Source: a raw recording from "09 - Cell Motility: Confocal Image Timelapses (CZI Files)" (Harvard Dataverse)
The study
Live cells carrying a constitutive red reporter were imaged hourly in hydrogels (3D culture inferred) to track motility. Conditions are Control, Stiff and CondMed (inferred: untreated, gel stiffening, conditioned medium), each with three gels and three fields per gel, in four sessions. Species, cell type and gel composition are not stated.

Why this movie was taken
It is one routine recording of that collection, not chosen for its content: Stiff, gel 3, field 2, first session. Both panels show one 639 µm field (1.07 µm/pixel; 10x/0.30 confocal). Left, grey: red reporter, maximum projection of 27 planes (nominal step 5.67 µm). Right: the same signal in red over brightfield, middle plane only, which the authors used to track gel drift. There are 11 frames, 1 h apart, labelled hours 2-12; what hour 0 marks and the time and dose of treatment are unknown. Contrast is fixed within the movie, gamma is 0.65 and the brightest parts saturate. Drift is uncorrected, so motion shared by the whole field is gel or stage drift. Cells can brighten or fade by moving in depth; brightfield objects without red may still carry the reporter. Large round outlines are unidentified.

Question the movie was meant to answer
Do individual cells move or change shape in this gel over the session, beyond any shared drift, and by how much?

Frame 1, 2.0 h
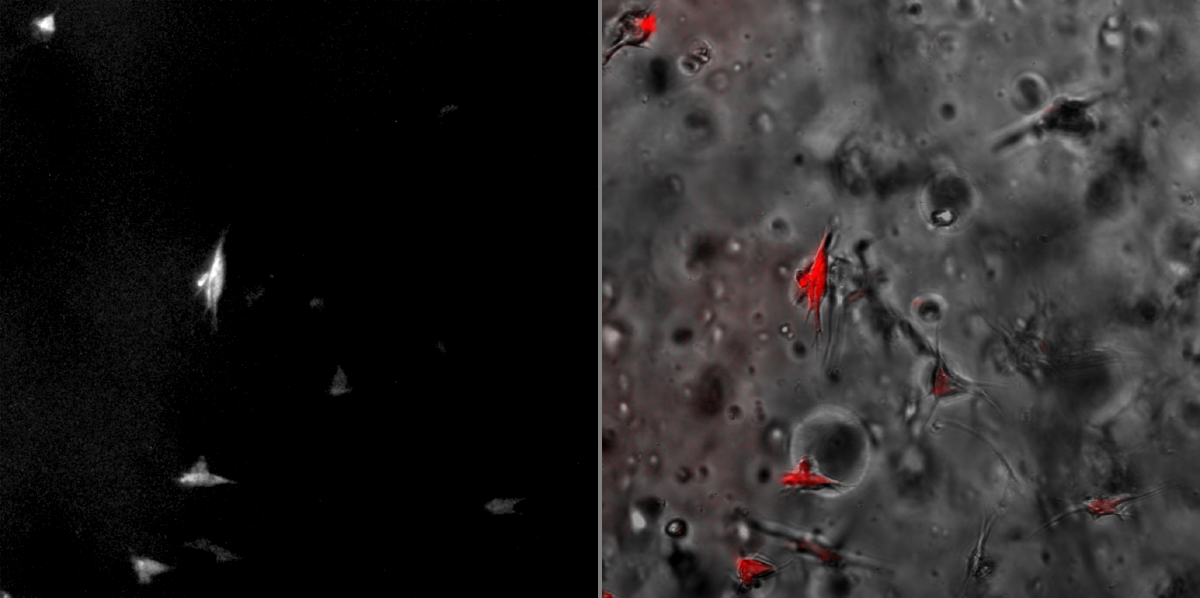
These are cells living inside a hydrogel, and many have a spread, mesenchymal form, probably fibroblast-like, although the cell type is not stated. In other 3D gels, such cells extend actin- and microtubule-supported protrusions, grip the matrix through integrins and pull with actomyosin. To move, they must also deform the network, degrade it or find gaps, and release the rear. Stiffening can strengthen traction and adhesion signalling while making a dense mesh harder to pass, so its effect on motility is not predictable. This recording asks whether individual cells move or reshape beyond shared drift. It has no control beside it, so it cannot isolate the effect of stiffness.

At 2 h the cells are already spread and anchored, as far as shape can tell. The brightest extends tapered processes about 110 µm tip to tip, plus a short side protrusion; a second, below it, is a flat wedge with a stubby upward arm beside a large round body of unknown nature. Their differing long axes suggest no common guidance cue. Several spindly, branched cells in brightfield carry little reporter signal, through weak expression or depth, so the reporter undercounts the population. One frame shows polarity of shape, not movement.

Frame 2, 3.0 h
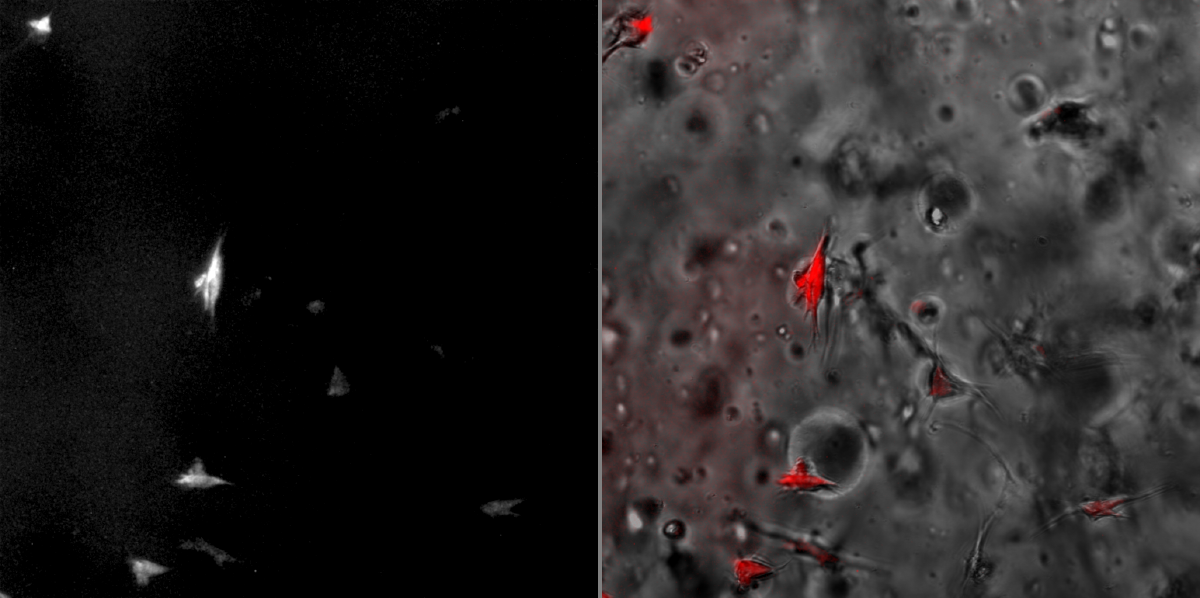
Most labelled cells stay anchored and keep their shape over this hour. The bright spindle cell, the wedge cell and the large round body beside it all shift about 3-4 µm the same way, which is gel or stage drift rather than crawling. The spindle cell keeps its long tapered ends and side protrusion, and the wedge keeps its upward arm, so neither shows net movement beyond drift.

The exception is a weakly labelled cell near the upper right. In brightfield, it loses most of its two long processes and becomes a compact, ragged body, while the round object next to it stays similarly sharp. That favours real retraction over a focus change, although processes tilting out of the plane could contribute. Probably its adhesions released and actomyosin pulled the processes in, which can precede repolarisation, division or death; one interval cannot say which.

A small rounded cell also brightens, but so do most other weak cells and the diffuse background, so a shared change in signal explains it better than anything this cell did.

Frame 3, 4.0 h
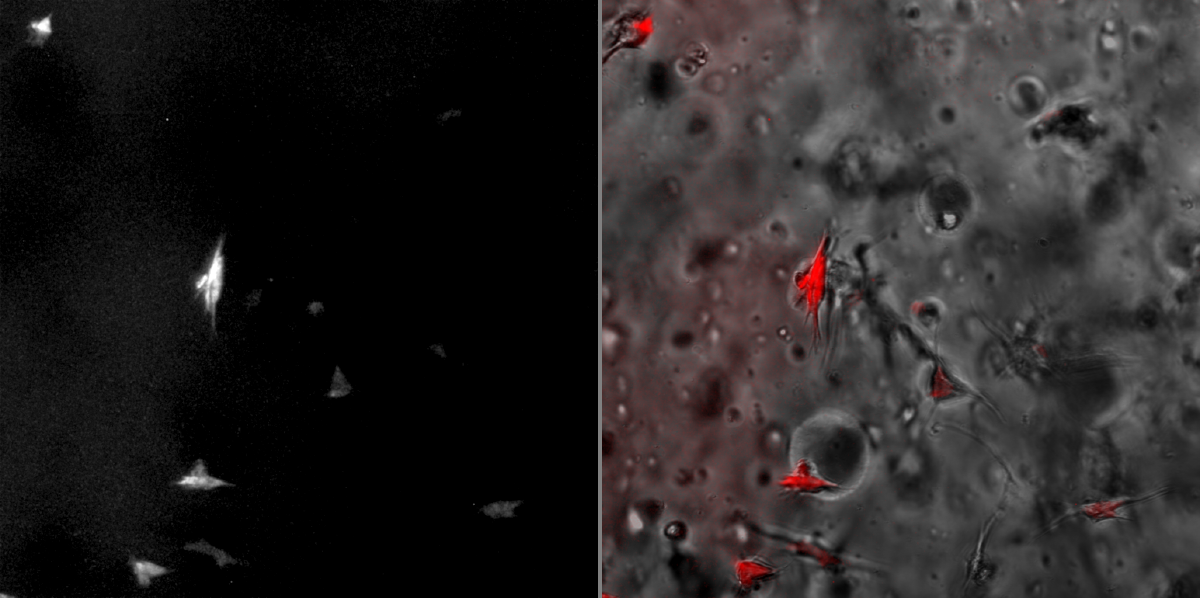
Most cells remain anchored. The spindle, the wedge and the fan-shaped cell with long fine processes keep their outlines and their places relative to neighbouring gel features, and any common shift is only a few micrometres. The earlier retracted cell stays compact, neither respreading nor dividing, so its collapse was not a brief focus flicker. Its fate remains open.

The clearest reshaping is in the central triangular cell. At 3 h its right side forked; now a single stout process continues down and right, and the side branch, about 20-30 µm long, has gone or merged with it. The body and the main tip hold position, so this is remodelling of protrusions without net crawling. Probably the branch lost adhesion and was pulled in by actomyosin while the better-anchored one was kept, although a branch leaving the focal plane is possible.

Inside the round body above, a bright inclusion shifts roughly 10 µm relative to the outline, which suggests a loose particle or cell in a cavity.

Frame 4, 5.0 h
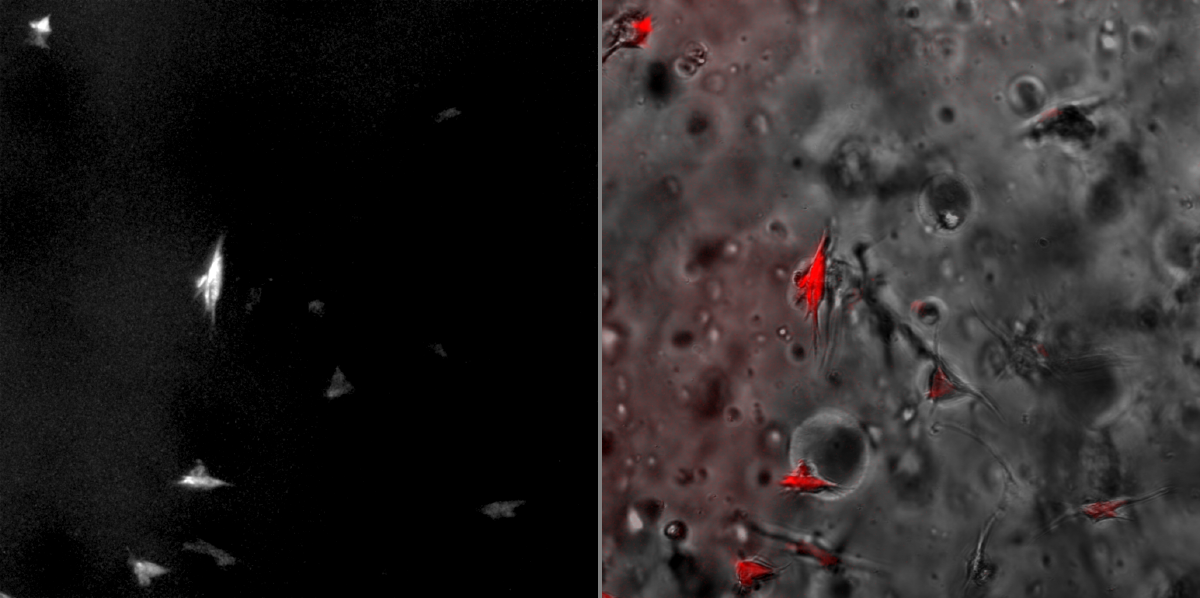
The cell near the upper right that had pulled in its processes is now respreading. Its ragged body has regained tapered ends, most clearly one toward the upper right, and spans roughly 100 µm in brightfield, while the round object beside it holds position and sharpness. This makes its earlier compaction look like reversible remodelling rather than death or commitment to division. Actin-driven extension and new adhesions would explain the recovery. Because brightfield shows only one plane, processes tilting out and back remain possible. The body has barely moved, so it is changing shape without clear migration.

The bright spindle cell also stays put: its two tips hold within a few micrometres, with almost no shared drift this hour. Beside its stubby side protrusion, a second, finer spike about 10-15 µm long is now clearer, probably a local exploratory extension. The wedge, triangular and fan-shaped cells remain in place, so activity at cell edges continues to exceed net displacement.

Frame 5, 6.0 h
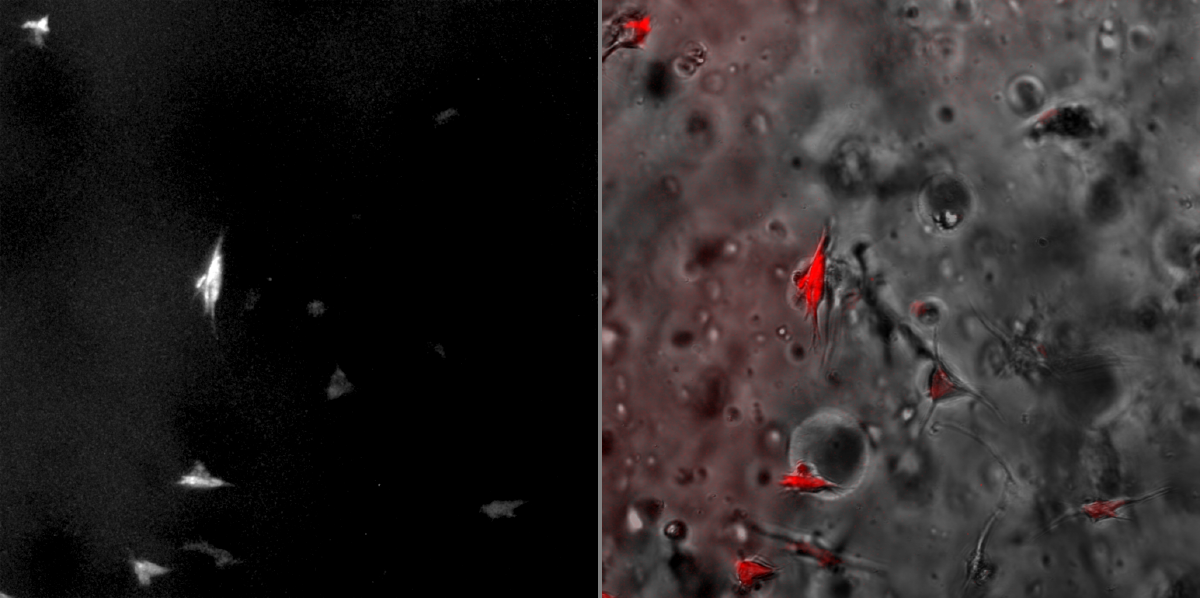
The cells keep probing the gel without travelling through it. The triangular cell lengthens the process from its lower left corner, from about 15-20 to 40 µm in an hour, while its body and its stout right-hand process hold position. A fainter process already lay along the same line at 2-4 h and looked shortest at 5 h, so the cell is probably re-extending along an old path rather than starting a new one. Actin polymerisation would drive this while the right-hand process anchors the cell. There is almost no shared drift. The neighbouring fan-shaped cell and the round object above stay equally sharp, which argues against a general focus change, although this process alone could have tilted into the plane.

The cell near the upper right has pulled in again: its upper right taper is gone, its left one is shorter, and its span falls to roughly 75-80 µm. Its recovery at 5 h was therefore temporary, and cycles of extension and retraction on weak adhesions now seem likelier than stable respreading.

The bright cell at the upper left corner pushes a side arm about 7 µm farther out while its main body holds. The spindle and wedge bodies stay put.

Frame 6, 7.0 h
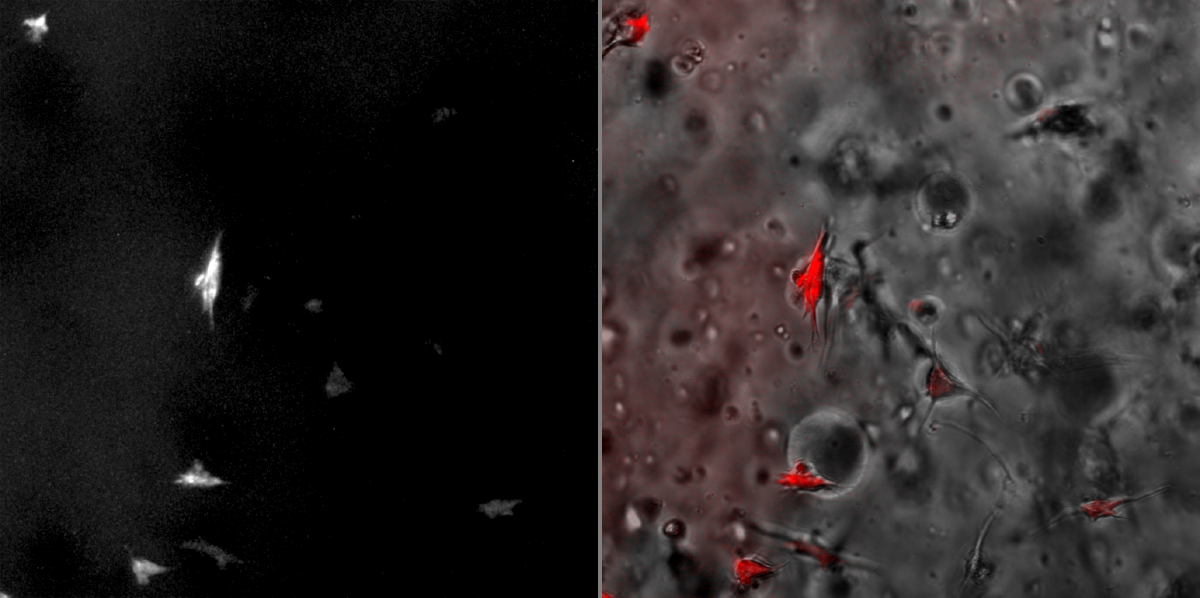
The weakly labelled cell near the upper right is extending again. Its left taper now reaches about 20-25 µm farther out as a dark, ragged point, restoring a span of roughly 100 µm, while its blunt right end and body stay put apart from the field-wide drift of about 2-3 µm. This new growth is on the side opposite the taper lost at 6 h, so the cell is probably switching its protrusive side without securing enough grip to pull itself forward. A faint pale streak already lay along this path at 6 h, so part of the lengthening could be an existing process coming into focus.

The triangular cell keeps its lower-left process at about the same length, which favours a lasting extension over a focus flicker. The spindle, wedge and fan-shaped cells hold position. Several weak cells dim together, more likely a signal or depth effect than a change in expression.

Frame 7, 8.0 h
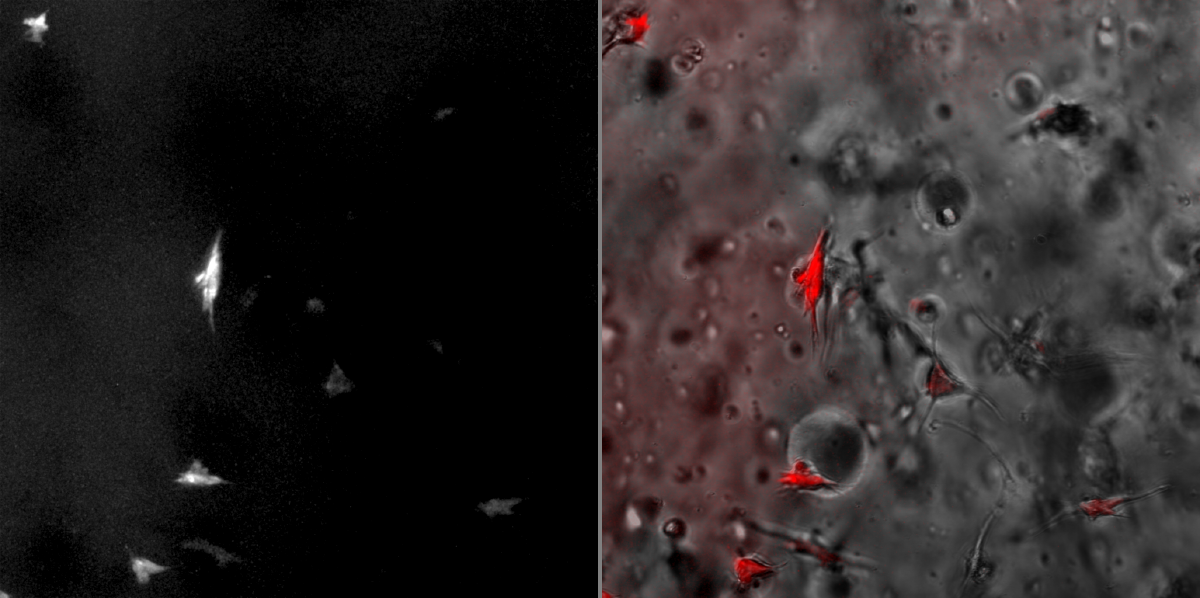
The weakly labelled cell near the upper right pauses rather than withdrawing fully. The left taper it extended by 7 h is still there: it is paler and thinner near the body, with a tip at most a few micrometres shorter, so the cell still spans about 90 µm. Its body has not moved toward that tip and its upper margin has become more ragged. The neighbouring round object stays sharp, which argues against a general focus change, although the taper alone could be tilting out of plane. Probably the adhesions at the far end still hold while the process thins under actomyosin tension, so the cell keeps its reach on this side without traction that carries the body forward.

The other cells hold their ground with almost no shared drift. The spindle keeps its tips and side protrusion within a few micrometres, and the triangular cell retains its stout right-hand and lower-left processes, so the lower-left one has now stayed extended for two hours. The bright inclusion in the round body shifts again by several micrometres, supporting a loose object inside it.

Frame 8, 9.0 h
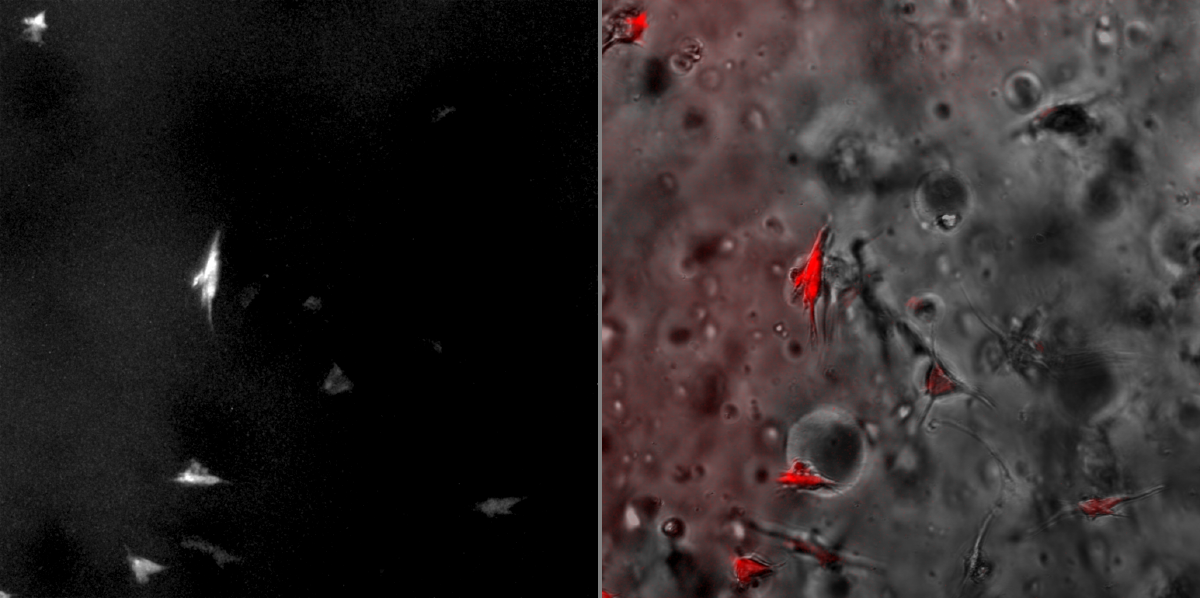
The weakly labelled cell near the upper right extends a second end. A taper returns at its upper right side, the side it withdrew at 6 h, and its ragged margin smooths, while its left taper persists slightly shorter. The span is now roughly 100-110 µm in brightfield, yet the body has not advanced. Probably actin is rebuilding one process while older adhesions still hold the other, so pull on both sides would cancel; tilt through the single brightfield plane could exaggerate the change.

The triangular cell redistributes its protrusions. Its stout right-hand process, steady until now, pulls back by about 15 µm, while its lower-left process becomes darker and sharper. Neighbouring gel features stay sharp, so this looks like a real shift of grip from one side to the other, although the cell could also be tilting.

The bright spindle cell swings the tip of its side protrusion about 5 µm toward the lower end, beyond a shared drift of only about 1.5 µm. The short prong beside its lower taper loses roughly 40% of its reporter signal, so that prong is probably thinning or retracting. Both main tips hold, which fits local remodelling by an anchored cell.

The wedge and fan-shaped cells keep their places. The inclusion in the round body shifts about 5 µm toward its lower edge, again behaving like a loose object.

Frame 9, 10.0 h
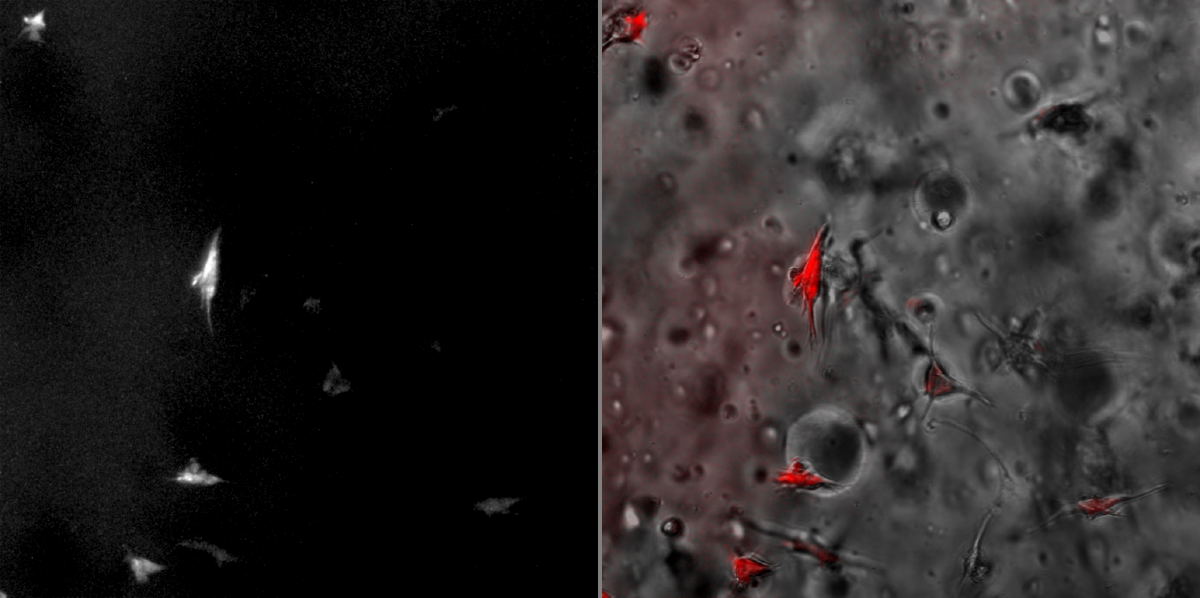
The cells spend this hour holding their grip, with modest remodelling and no visible travel. The weakly labelled cell near the upper right keeps both tapers, and the left one reaches farther but looks paler, bringing the span to roughly 110-120 µm. Two ends are now extended at once, which suggests that adhesions on both sides are resisting actomyosin tension, although one hour cannot establish stable spreading, and its body still has not advanced.

The spindle cell keeps its upper tip and side protrusion in place. A fine strand beside its lower taper is now easier to separate, but that tip changes by only about 4 µm, too little to call growth. The wedge's outline also shifts by only a few micrometres. In the triangular cell the right-hand process stays pulled in, while the lower-left one becomes paler and appears shorter, roughly 25 µm; part of that may be tilt. The fan-shaped cell's fine upper left process is no longer visible beyond its bend, about 30 µm short of its reach an hour ago, through retraction or loss of focus.

Weak cells and the diffuse background dim together, so an optical or acquisition change is likelier than lower reporter expression.

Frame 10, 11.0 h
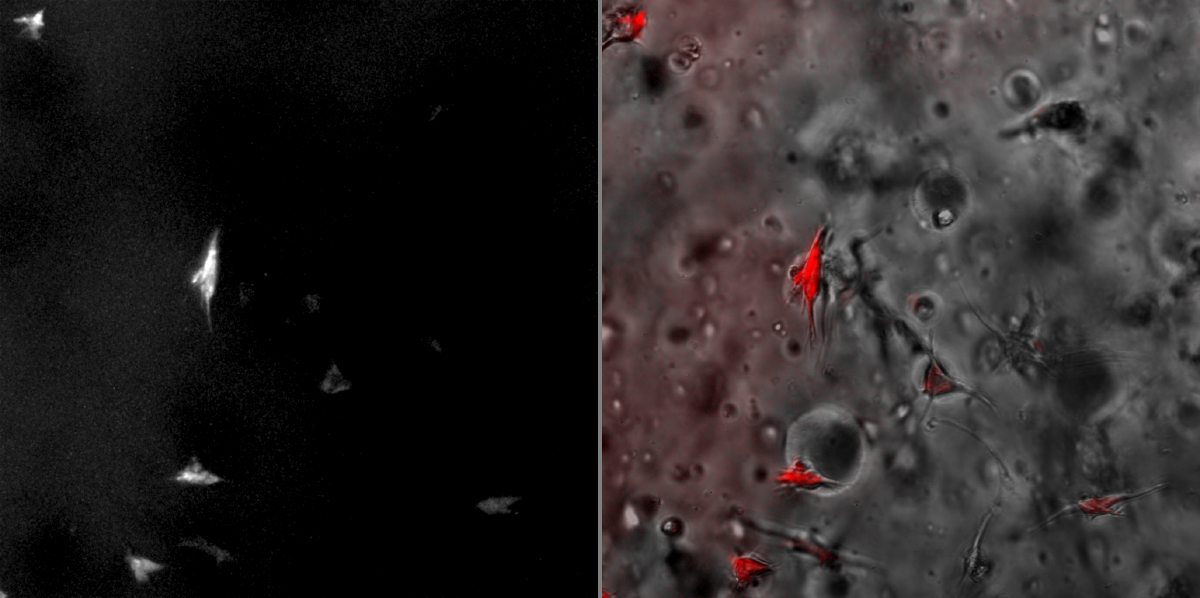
The weakly labelled cell near the upper right now commits to one side. Its upper right taper is gone, leaving a blunt, ragged end, while the left taper becomes much darker and thicker without reaching clearly farther. The body has barely moved, and the neighbouring round object stays sharp. The two-ended hold seen at 10 h was therefore a pause, not stable spreading. Probably adhesions on one side released while the cell reinforced the other, a shift of polarity without enough lasting grip to pull the body along, although tilt through the plane could add to it.

The fan-shaped cell's fine upper left process is visible again along the path it occupied at 9 h, and the process on its upper side changes from straight to hooked. Both may be remodelling, but processes this thin could simply have come into focus. The triangular cell re-extends its right-hand process by roughly 10 µm, reversing part of the earlier pull-back, while its lower-left process stays pale and about 25 µm long.

The bright upper left cell pushes its side arm about 8 µm farther out. The spindle cell holds both tips and its side protrusion within about 4 µm, and the wedge stays put.

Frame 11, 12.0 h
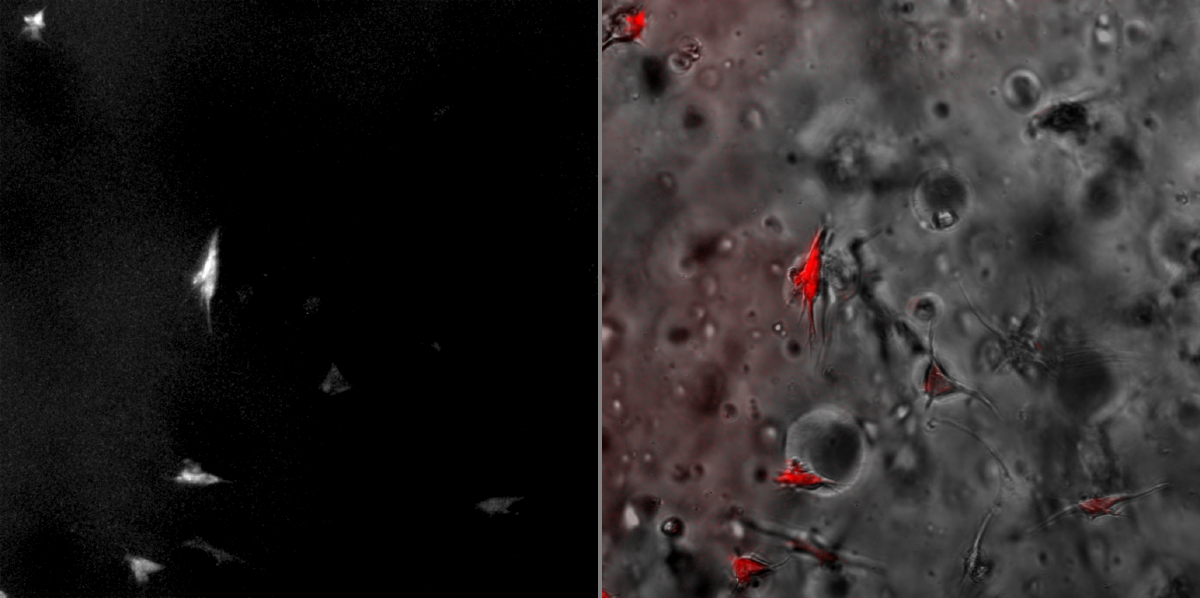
The weakly labelled cell near the upper right reverses sides. It withdraws the left taper that had thickened by 11 h, about 30 µm, leaving a short knob, and a taper some 20-25 µm long returns at its upper right end. Its span stays near 85-90 µm and its body does not move. Probably adhesions failed on one side under actomyosin tension as actin rebuilt the other, although tapers tilting through the brightfield plane remain possible.

The triangular cell also shortens one side: its lower-left process is now a dark stub of about 10-15 µm, down from roughly 25 µm, while its right-hand process is extended again and its body holds. That extension was therefore temporary too, though it lasted hours.

The wedge cell, until now nearly static, remodels slightly: its upward arm becomes blunter and leans about 8 µm left, while its right tip tapers about 5-7 µm farther out. The neighbouring spindle keeps both tips and side protrusion within a few micrometres, so drift does not explain this. The upper left cell pulls its side arm back by about 9 µm, reversing its 11 h extension.

Over the session, the trackable cells reshape at their edges by roughly 5-30 µm while their bodies show no clear travel beyond drift. Without a control in the same recording, this anchoring cannot be attributed to stiffness.

